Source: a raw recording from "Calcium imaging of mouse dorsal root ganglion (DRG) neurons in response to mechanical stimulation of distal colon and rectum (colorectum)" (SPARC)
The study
The authors keep mouse DRGs connected to the distal colon and rectum ex vivo, in Krebs solution at 32–34°C, stimulate the colorectum mechanically and then chemically, and map which DRG neurons respond.

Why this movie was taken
It is one of many recordings collected to characterise colorectal sensory neurons and locate them in thoracolumbar and lumbosacral ganglia; it was not chosen for what it shows. It films the L6 DRG of mouse 20200623 (male, 17.2 weeks, saline group). VGLUT2 sensory neurons express GCaMP6f (brighter when calcium rises); widefield. Only a small share of a ganglion's neurons serve the colon. The stimulus, inferred from the file name, is probably graded colorectal distension (15 to 60 mmHg); onset times are not recorded. Top: fluorescence, reduced in size. Bottom: same field, aligned, each spot's rise over its baseline relative to its surroundings (black none, white 7%), lightly smoothed in space and time. It hides field-wide changes; focus shifts, movement or drifting debris can light it up, and rings or crescents are probably dust. 175 frames over about 35 s (timing estimated from this mouse's other recordings), one in 12 kept, so brief events can be missed. Scale not recorded.

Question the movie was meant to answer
Does calcium change in any neurons of this ganglion during the recording, and if so where and when?

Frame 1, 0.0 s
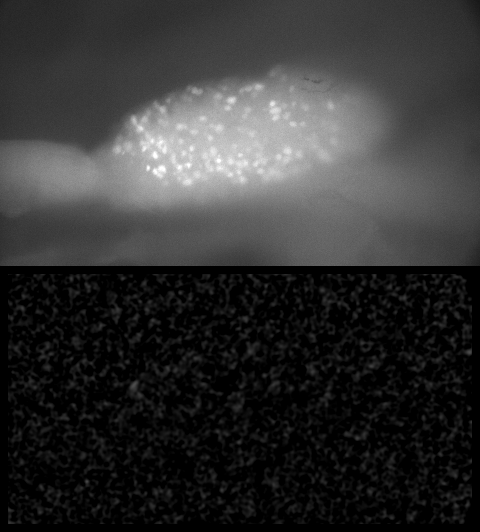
This L6 ganglion houses the cell bodies of sensory neurons whose single axon splits, one branch running to peripheral tissue and the other to the spinal cord. From other work, L6 colorectal afferents travel mainly in the pelvic nerve. Stretch of the gut wall opens mechanically gated channels in their endings, and the resulting spikes travel centrally and also invade the soma. There, voltage-gated channels admit calcium, which GCaMP6f in VGLUT2 neurons reports as a brightening that builds over a burst and fades within a second or so. If the stimulus is graded distension, as is probable, only scattered somata should answer, since most neurons here serve skin, muscle or other viscera, and stronger pressure should recruit higher-threshold ones.

At the start the ganglion appears quiet. Dozens of somata stand out, densest toward the end that tapers into the attached nerve trunk and along one flank, but their steady brightness reflects indicator level, resting calcium and depth in focus, not firing. Relative to baseline, almost nothing exceeds noise. One faint patch, among the bright somata at the margin near the tapered end, could be a weakly active neuron or slight tissue movement at a high-contrast edge; a single frame cannot decide.

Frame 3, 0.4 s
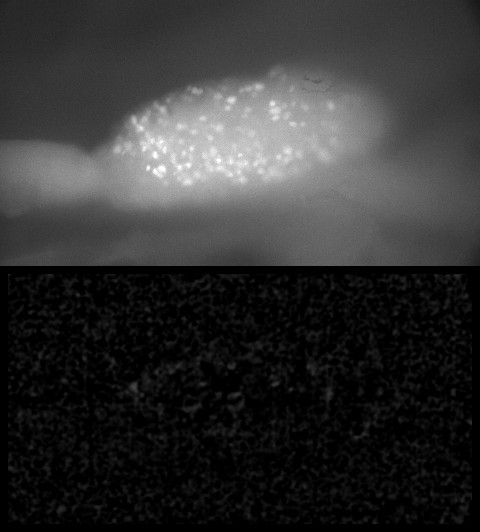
No L6 neuron shows a convincing calcium transient over this 0.4 s. The patch at the margin near the tapered end persists at about the same low level, without the climb expected of a soma during a spike burst. Its steadiness rules out a one-frame noise flicker, but not a soma whose calcium was already slightly raised.

Fainter arcs have emerged along that flank and around mid-ganglion somata, several beside spots darker than noise. Such paired gains and losses suggest the ganglion shifting or changing focus by a fraction of a cell rather than calcium entering cells, and the marginal patch probably shares that cause.

The colonic afferents here are therefore either not yet stimulated, below threshold, or firing too sparsely for GCaMP6f to report; without onset times, these cannot be told apart.

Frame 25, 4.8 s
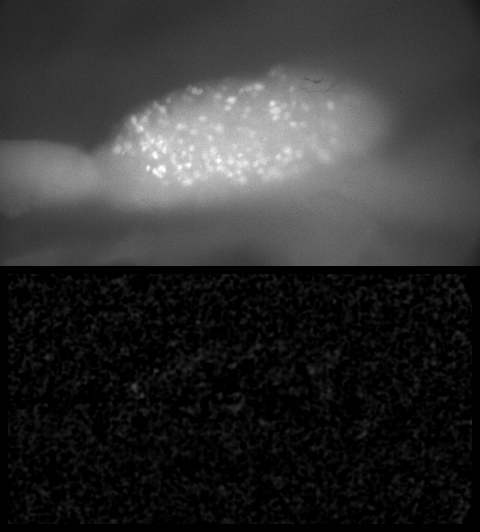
The L6 neurons stay quiet through these 4.4 s: no soma makes the rise and fall that a spike burst would produce. The marginal patch near the tapered end holds a low, nearly constant level, flickering no more than its surroundings. GCaMP6f would have faded within a second or so of a single burst, so one burst cannot explain it. Steady low-rate firing or slightly raised resting calcium could, but the arcs along the same flank and at mid-ganglion also persist and look slightly weaker by the end, which fits a small, slowly relaxing displacement or focus offset better.

If distension has begun, it has not driven detectable firing in the somata in focus. Low-threshold colonic afferents would be expected to answer early in a pressure ramp, so probably the pressure is still low or not yet applied, or few such cells lie in this focal plane. Isolated spikes could still escape detection in widefield, where out-of-focus glow dilutes small signals.

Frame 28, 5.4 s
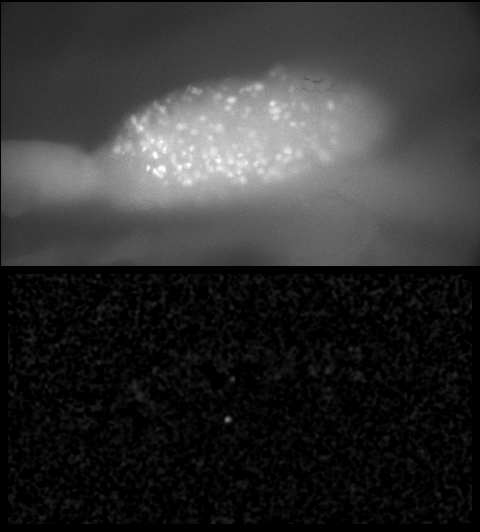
Two neurons in the middle of the ganglion have begun to fire almost together. One lies among the somata toward the flank opposite the marginal patch, the other nearer the marginal-patch flank. Both are absent at 5.0 s, start at 5.2 s and strengthen at 5.4 s, when their fluorescence stands about 4 and 6% above the first 5 s. That stepwise climb is what GCaMP6f would show as successive spikes invade a cell body and calcium enters faster than it is cleared.

The second spot lies close to a darkened area, but it is compact and rises by far more than silent neighbouring somata, which stay within about 1%, so firing explains it better than movement. The marginal patch drops in the same few tenths of a second, which would fit a slight tug on the ganglion as the gut is loaded.

Two near-simultaneous onsets after 5 s of quiet suggest a common trigger, such as the first pressure step, though coincident spontaneous firing is possible and nothing here identifies the cells as colonic.

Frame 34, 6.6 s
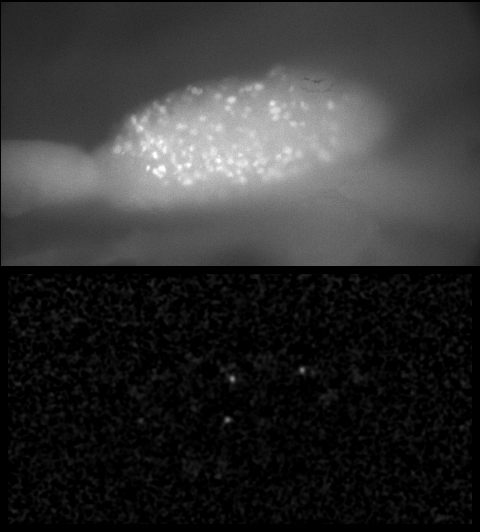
This L6 ganglion now has a small, scattered set of four active neurons that switched on within about half a second. The cell nearer the marginal-patch flank keeps climbing to about 6.4 s and then holds. The third, farther toward the end away from the tapered trunk, starts to rise at 5.4 s and is still strengthening at 6.6 s. A fourth, near the tapered end, has been climbing in fluorescence since 5.4 to 5.8 s, although it stands out as a faint spot only at 6.6 s.

The first neuron peaks near 5.7 s and then dims, which suggests an adapting spike rate, while its companions are still accumulating calcium. Near-simultaneous starts followed by different courses would fit one pressure step reaching several afferents that differ in gain and adaptation, more than a slow ramp recruiting them threshold by threshold. The stimulus remains unconfirmed.

The marginal patch fades further, supporting a small displacement there rather than a firing cell.

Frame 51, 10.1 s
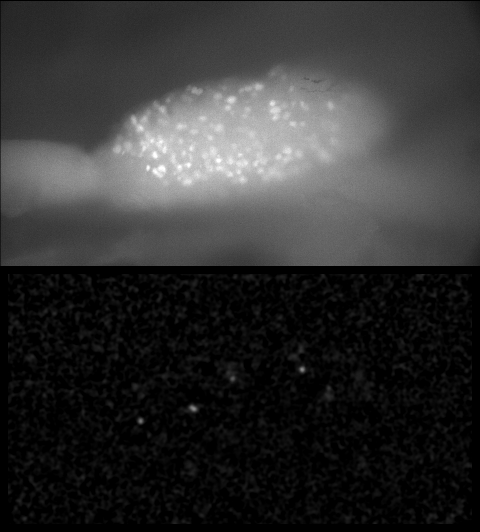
Different L6 neurons now follow different firing patterns, so the active set is turning over rather than simply growing. The first neuron fades from 6.6 s and is nearly lost in noise by 8.4 s. That is slow for GCaMP6f decay alone, so its spike rate probably tapers, as in an adapting afferent. The other mid-ganglion neuron holds until about 9.5 s, then weakens, while the one toward the far end stays raised throughout, implying sustained firing.

The neuron near the tapered end peaks at 7.4 s, falls to about a third of that rise at 8.4 s and recovers from 8.9 s, so its firing is interrupted rather than ended. As it dips, a mid-ganglion soma on the marginal-patch side rises by about 5% and subsides by 10 s, a short, separate burst. Between these two cells, another site flickers near 7.4 to 7.8 s and rises clearly from 9.7 s; its elongated shape may mean two adjoining cells. A soma beyond mid-ganglion also begins a faint, slow rise.

Such mixed adaptation and recruitment would fit a held distension, but intermittent spontaneous firing remains possible. Diffuse patches toward the far end look more like movement or out-of-focus signal.

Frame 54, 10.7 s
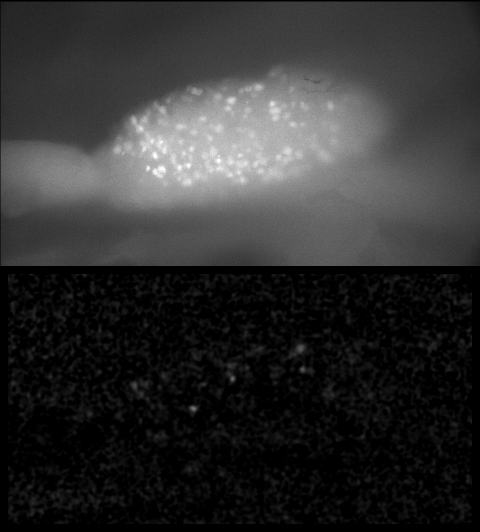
The set of active neurons is changing over: two cells slow their firing while others start. The neuron near the tapered end holds to 10.3 s and then loses about 40% of its calcium rise by 10.7 s. The neuron toward the far end also dims, its first clear drop after seconds of steady firing. Clearance of calcium as spikes slow would give such falls in GCaMP6f within a few tenths of a second, and in both cells fluorescence is still well above its starting level, so firing need not have stopped.

In the opposite direction, the mid-ganglion soma on the marginal-patch side and the one beyond it gain about 2 to 4% in fluorescence, while the second neuron to respond and the elongated site stay raised.

Light reaching the whole field, including the background outside the ganglion, drops by 3 to 4% from 10.3 s, so illumination rather than tissue movement explains most of the general darkening. The single-cell changes are measured against each cell's surroundings and go both ways, so they survive it. The marginal patch returns as a smear, probably a small shift. A second patch, beside the far neuron, is wider than a sharply focused soma, so it could be a neuron lying deeper, or debris.

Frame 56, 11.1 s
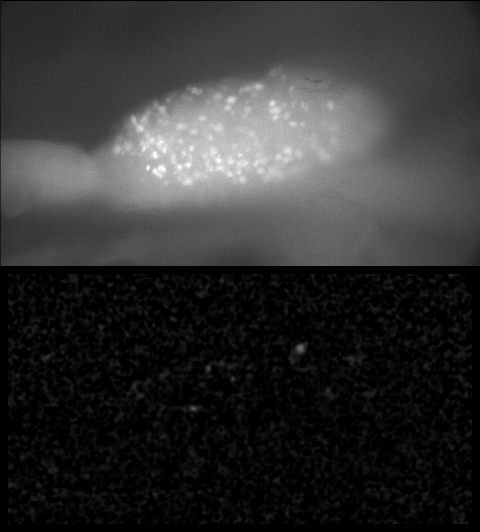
Calcium is clearing from several of the L6 neurons that were active, but none of the main ones has returned to rest. The far neuron drops by about 30% in this interval yet keeps more than half of its earlier rise, even though it is lost in the noise of the activity map, whose baseline was itself set partly while these cells were active. The neuron near the tapered end falls further, to about 4% above its starting level. The second neuron to respond and the elongated site also weaken. GCaMP6f would fall this way if spiking slowed sharply in several cells together.

Field brightness recovers by 11.1 s without any of these cells recovering, so their declines are not an effect of illumination. A drop in pressure would quiet afferents together like this; adaptation or the ends of spontaneous bursts could too, but would have to coincide.

One cell goes the other way: the mid-ganglion soma on the marginal-patch side keeps brightening and is now a faint, compact spot, probably a neuron starting to fire. The patch beside the far neuron strengthens slightly. It lies next to the dark strands on the ganglion surface and is broad, so a deeper neuron and shifting debris are both possible.

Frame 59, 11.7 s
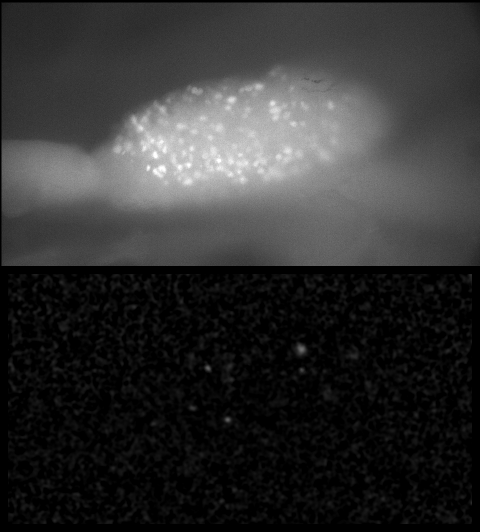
Activity in the L6 ganglion is shifting between neurons, and a new round of firing is beginning. The small soma on the marginal-patch side of mid-ganglion strengthens by 11.3 s and stays raised to 11.7 s, about 8 to 10% above its starting fluorescence, so it is now firing well beyond its short burst near 8.7 s. From 11.5 s the first neuron to respond rises again, in the same place as before, and the far neuron near the surface strands turns upward from its low at 11.3 s. Meanwhile the elongated site and the second neuron to respond keep fading, and the neuron near the tapered end reaches its lowest level so far.

Opposite changes in nearby somata, while the smears continue to fade, favour cell-by-cell firing over movement. Two cells turning upward within about 0.2 s of each other suggest a shared trigger, but irregular bursts that happen to coincide remain possible.

The patch beside the surface strands persists in one place and looks rounder, which makes a neuron slightly out of focus somewhat more plausible, though debris remains possible.

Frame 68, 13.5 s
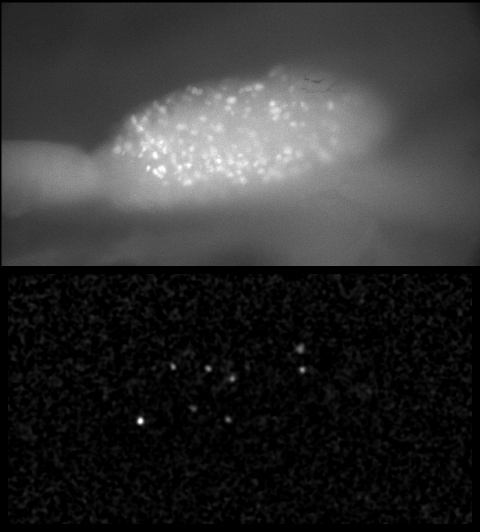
More L6 neurons are now active together than at any earlier point, and several restart within a few tenths of a second. The neuron near the tapered end climbs from its low at 11.7 s to near the top of the scale by 12.3 s and stays there, rising to about 15% above its starting level against 10% at most in its first period of activity. The second neuron to respond, in mid-ganglion, recovers by 12.1 s and holds, and the far neuron beside the surface strands returns to its earlier plateau. GCaMP6f would decay within that second, so spikes must keep admitting calcium in all three.

The elongated site rebounds with them but weakens again from 12.5 s. A new neuron, toward the tapered end on the marginal-patch side, emerges from about 12.5 s. The neighbouring soma that began firing near 11 s nearly vanishes at 12.9 s and returns by 13.3 s, consistent with a short pause.

The patch beside the surface strands holds its level and position, so a neuron slightly out of focus is more plausible than drifting debris.

A joint restart, stronger in one cell and with a new one added, fits a second and higher pressure step better than independent spontaneous bursts, although the separate pauses show that each cell also follows its own course.

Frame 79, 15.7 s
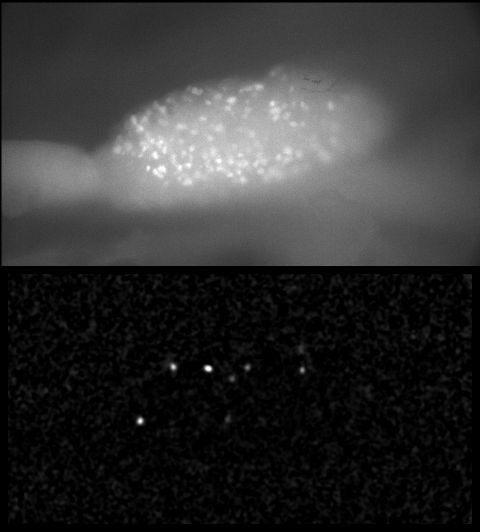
Firing in the L6 ganglion is becoming concentrated in fewer, stronger neurons. A mid-ganglion soma on the marginal-patch side climbs from modest at 13.5 s to near the top of the scale by about 15 s and stays there. A rise this long probably means its spike rate is increasing, because a single burst would already be fading. Its neighbour toward the tapered end holds, then brightens after about 14.9 s. The soma beyond it, whose calcium has been slightly raised since about 10.7 s, strengthens from 13.7 s and holds at a moderate level.

The neuron near the tapered end has now stayed bright for over 3 s and dims only slightly, so this burst has become a sustained discharge. Meanwhile the elongated site is lost in noise by about 14.9 s, and the soma toward the opposite flank declines unevenly to a weak signal, as if one had nearly stopped firing and the other were adapting.

The spot near the surface strands persists while the broad patch beside it fades, so the patch remains doubtful. Sustained discharge in some cells with adaptation in others fits a held distension, but neither the stimulus nor the cells' targets are shown.

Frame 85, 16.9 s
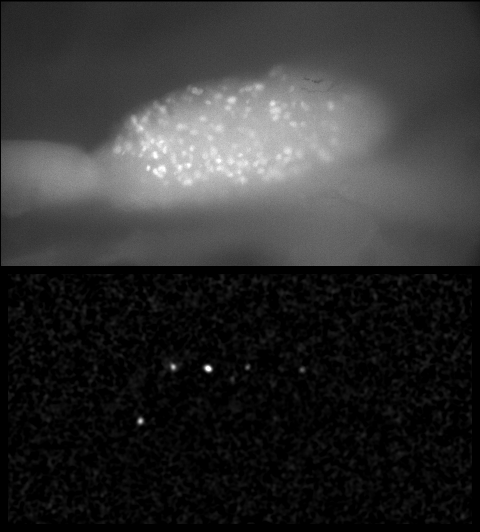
Most active L6 neurons are slowing their firing while one keeps discharging strongly, and no new cell joins. The mid-ganglion soma on the marginal-patch side stays at the top of the scale for the whole 1.2 s, so spikes must still be admitting calcium about as fast as it is cleared, although a modest change could be hidden at that limit. Its neighbour toward the tapered end holds with only slight dimming. The neuron near the tapered end keeps its long discharge but fades from about 16.5 s, which suggests a falling spike rate rather than an abrupt stop.

The weaker cells change unequally. The soma toward the opposite flank reaches noise by about 16.5 s. The second neuron to respond and the one near the surface strands dim in step with the cell near the tapered end, but both remain clearly above their starting levels.

Three cells slowing together about 5 s after they rose together would fit the end of a pressure step. Afferents adapting to a held pressure fit nearly as well, and spontaneous bursts ending by chance less so. The ambiguous patch beside the strands also sinks to near noise, without revealing its origin.

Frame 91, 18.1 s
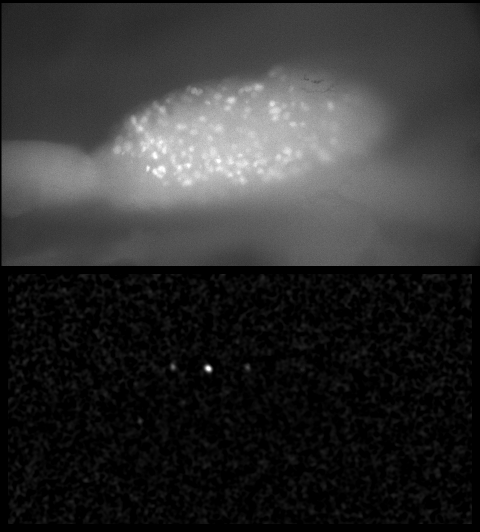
Three L6 neurons wind down together while the strongest keeps firing. The neuron near the tapered end finishes a discharge of roughly 5 s, falling smoothly from 16.9 s to its low at 17.9 s. The neuron near the surface strands and the second neuron to respond fall over the same second. None empties completely: each keeps calcium about 4 to 6% above its level in the first 5 s, so firing has slowed sharply or the last calcium is still being cleared.

The neighbour of the strongest cell follows a separate course, holding until about 17.5 s and then dimming, while the soma beyond it persists. The strongest soma stays at the top of the scale throughout, and no smears appear, so movement explains these declines poorly.

These three cells also dipped together near 11.5 s and rose together near 12 s. In this preparation colorectal distension has been given as 5 s steps of 15, 30, 45 and 60 mmHg [PMC6513768], so a step ending near 16.8 s would explain their shared timing. The other cells would then be slowly adapting, or driven by something else. At 18.1 s the cell near the tapered end may already be rising again.

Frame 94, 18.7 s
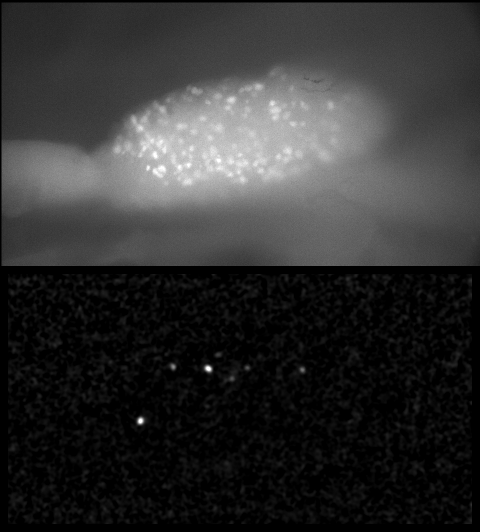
The neurons that wound down together have restarted together, led by the one near the tapered end, which is probably firing its fourth burst. Only a trace at 18.1 s, it climbs through 18.3 s and is near the top of the scale by 18.5 to 18.7 s, as expected when closely spaced spikes admit calcium faster than the soma clears it.

The neuron near the surface strands and the second neuron to respond, just beyond the strongest cell, both turn upward at 18.3 s and strengthen to 18.7 s. This is the third time these three have risen within a few tenths of a second of one another, after about 5.4 and 12 s, so the onsets are roughly 6.4 s apart. Successive pressure steps of about 5 s with short gaps would produce this, and coincidence now looks unlikely.

A faint new spot appears beside the strongest neuron, toward the marginal-patch flank, probably a weakly active soma. The strongest neuron stays at the display limit, its neighbour toward the tapered end recovers slightly, and the soma beyond it stays level, so these cells do not follow the step timing. These mixed changes, without smears, argue against movement.

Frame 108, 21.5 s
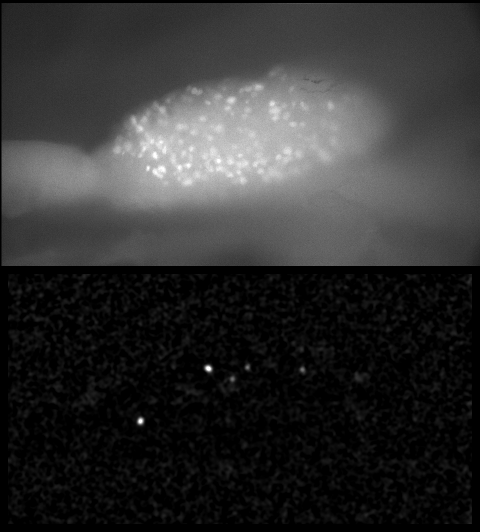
Two L6 neurons now discharge strongly side by side. The one near the tapered end has turned its fourth burst into sustained firing, staying near the top of the scale for almost 3 s. The strongest mid-ganglion soma also stays at the limit, so in both cells spikes probably keep admitting calcium about as fast as it is cleared.

Weaker cells diverge. The strongest cell's neighbour toward the tapered end flickers, recovers by 19.7 s and is lost in noise by about 21.3 s, probably as its spiking falls away. The faint soma that appeared beside the strongest cell also fades by about 20.7 s. The second neuron to respond holds steady, as does the one near the surface strands, both alongside the cell near the tapered end, while the soma beyond the strongest cell becomes slightly clearer. A held pressure would sustain the three synchronised cells; the neighbour's separate decline means it either adapts faster or has a different drive.

A diffuse patch toward the far end, visible from about 19.7 s, is broader than a soma and changes shape, so out-of-focus signal or slight movement explains it better than recruitment.

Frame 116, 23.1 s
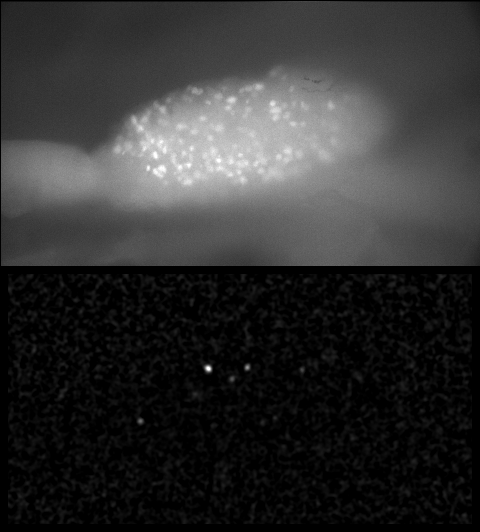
The neuron near the tapered end is winding down its fourth discharge after about 4 s. Its signal slips from about 22.1 s and is weak but still detectable at 23.1 s. That decline, spread over about a second, probably reflects a tapering spike rate followed by calcium clearance rather than an abrupt stop. The neuron near the surface strands holds until 22.9 s and dims only at 23.1 s, and the second neuron to respond does not yet decline. The tapered-end cell therefore seems to adapt within a discharge that its partners sustain, rather than all three being switched off at once.

The remaining cells follow their own courses. The strongest soma stays at the display limit, while the soma beyond it, toward the far end, becomes brighter, suggesting faster firing. The strongest cell's neighbour toward the tapered end returns weakly at 21.7 to 22.1 s, then fades, probably after a short burst. Opposite changes without smears argue against movement. A faint, diffuse spot between these cells and the tapered end, seen from 22.5 s, is undecided.

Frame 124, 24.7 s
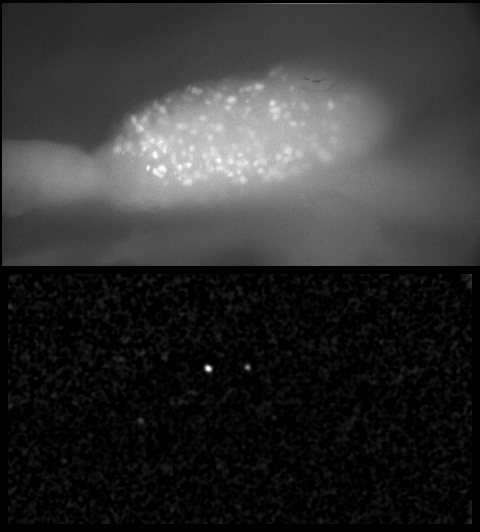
Three L6 neurons end a discharge together and two others keep firing. The neuron near the tapered end, the one near the surface strands and the second neuron to respond all sink toward their lows by about 24.3 s, though each keeps a few percent of calcium above its starting level. This is their third shared decline, after those near 11 and 17.5 s. The diffuse spot fades too.

The strongest mid-ganglion soma stays at the display limit; its calcium has been high for about 9.5 s with little visible adaptation. The soma beyond it stays active and dims slightly by 24.7 s. The strongest cell's neighbour toward the tapered end goes its own way, rising weakly at 23.3 to 23.7 s and disappearing by about 24.5 s, probably another short burst.

At 24.7 s the neuron near the tapered end reappears faintly. If this becomes a burst, it would follow onsets near 5.5, 12 and 18.3 s at roughly 6.4 s intervals. A fourth 5 s pressure step after a short gap would fit, since distension here has been given as four such steps [PMC6513768]; an intrinsic bursting cycle would have to be shared by three separate cells.

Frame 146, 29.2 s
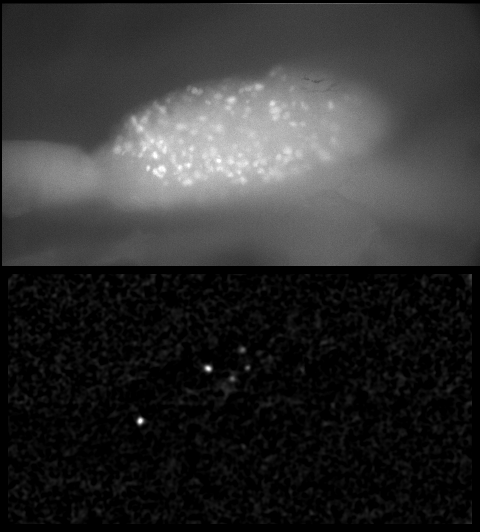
The synchronised L6 neurons have begun a fourth shared discharge. The neuron near the tapered end, a trace at 24.7 s, is near the top of the scale by 25.5 s and stays high to 29.2 s apart from a dip at 27.6 s, so repeated spikes probably keep reloading calcium. The neuron near the surface strands and the second neuron to respond rise with it at 24.9 s. Shared onsets near 5.5, 12, 18.3 and 24.8 s are about 6.4 s apart, and recordings of other ganglia in this dataset labelled as distension also show four 5 s responses at that spacing, so graded pressure steps are the likeliest drive. The strand neuron dims only at 29.2 s and is still clearly above rest.

The strongest soma stays near the display limit, now for about 14 s, while the one beyond it weakens slightly. The faint soma beside the strongest cell flickers at 25.1 to 26.8 s. A different soma, farther toward the far end and close to the marginal-patch flank, begins to rise near 26.4 s and is clear by 29.2 s, a late recruit that could have a high threshold. The second neuron to respond lies within a diffuse, shape-changing haze, so slight movement may add to its signal but does not create it.

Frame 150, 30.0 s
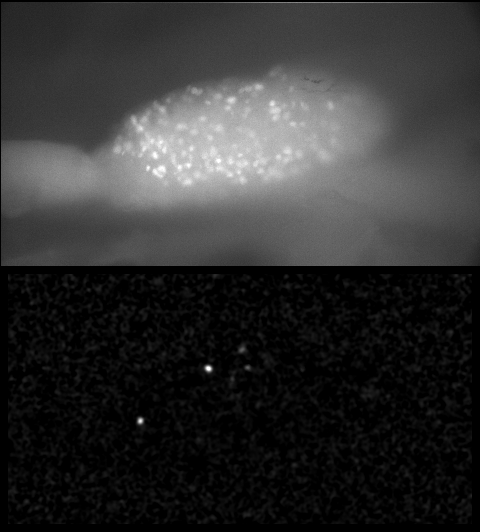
The three synchronised L6 neurons are starting to wind down their fourth discharge together, about 5 s after it began. The neuron near the tapered end dims in small steps from 29.4 to 30.0 s but remains strong, and the second neuron to respond and the one near the surface strands fall with it. GCaMP6f in the tapered-end cell would probably fall faster if spiking had stopped at once, so a slowing spike rate fits better. The end of a 5 s pressure step would act on all three in this way. Mouse colonic motor complexes usually recur over minutes, so they would not explain a 6.4 s cycle.

The strongest soma stays at the display limit and the soma beyond it holds, so the drop is specific to these cells rather than a focus change. The late-recruited soma toward the marginal-patch flank persists, slightly dimmer. The haze around the second neuron fades along with it; the haze is probably out-of-focus signal or slight movement, but the compact spot inside it sits where that neuron has fired since 5.2 s, so it is a cell.

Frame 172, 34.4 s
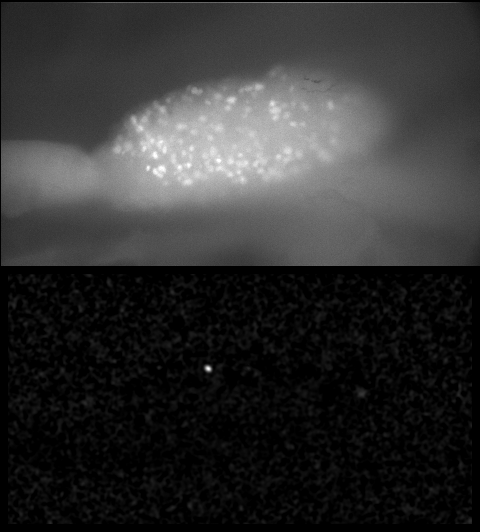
The synchronised L6 neurons fall silent and the strongest one keeps firing. The neuron near the tapered end stops its discharge: its signal is weak at 30.8 s, a trace by 31.4 s and then lost, settling about 2 to 3% above its starting fluorescence as calcium is cleared. The second neuron to respond and the one near the surface strands decline with it, the former reaching rest by about 33 s. None restarts, although another cycle would predict an onset near 31 s. Four shared discharges and then silence match a protocol of four pressure steps [PMC6513768] better than an ongoing rhythm.

Other cells keep their own time. The late-recruited soma fades after 31.8 s. The soma beyond the strongest cell brightens slightly at 33.0 s and then dims; it is lost in the activity map at 34.4 s but its fluorescence is still about 4.5% above its starting level. The first neuron to respond gives a brief, weak signal at about 32.2 s.

The strongest soma stays near the display limit, now for about 19 s, well past the shared discharges. It therefore adapts and recovers very slowly, or fires without the stimulus. A faint, diffuse patch toward the far end from 33.0 s is more likely out-of-focus signal or movement than a recruited neuron.

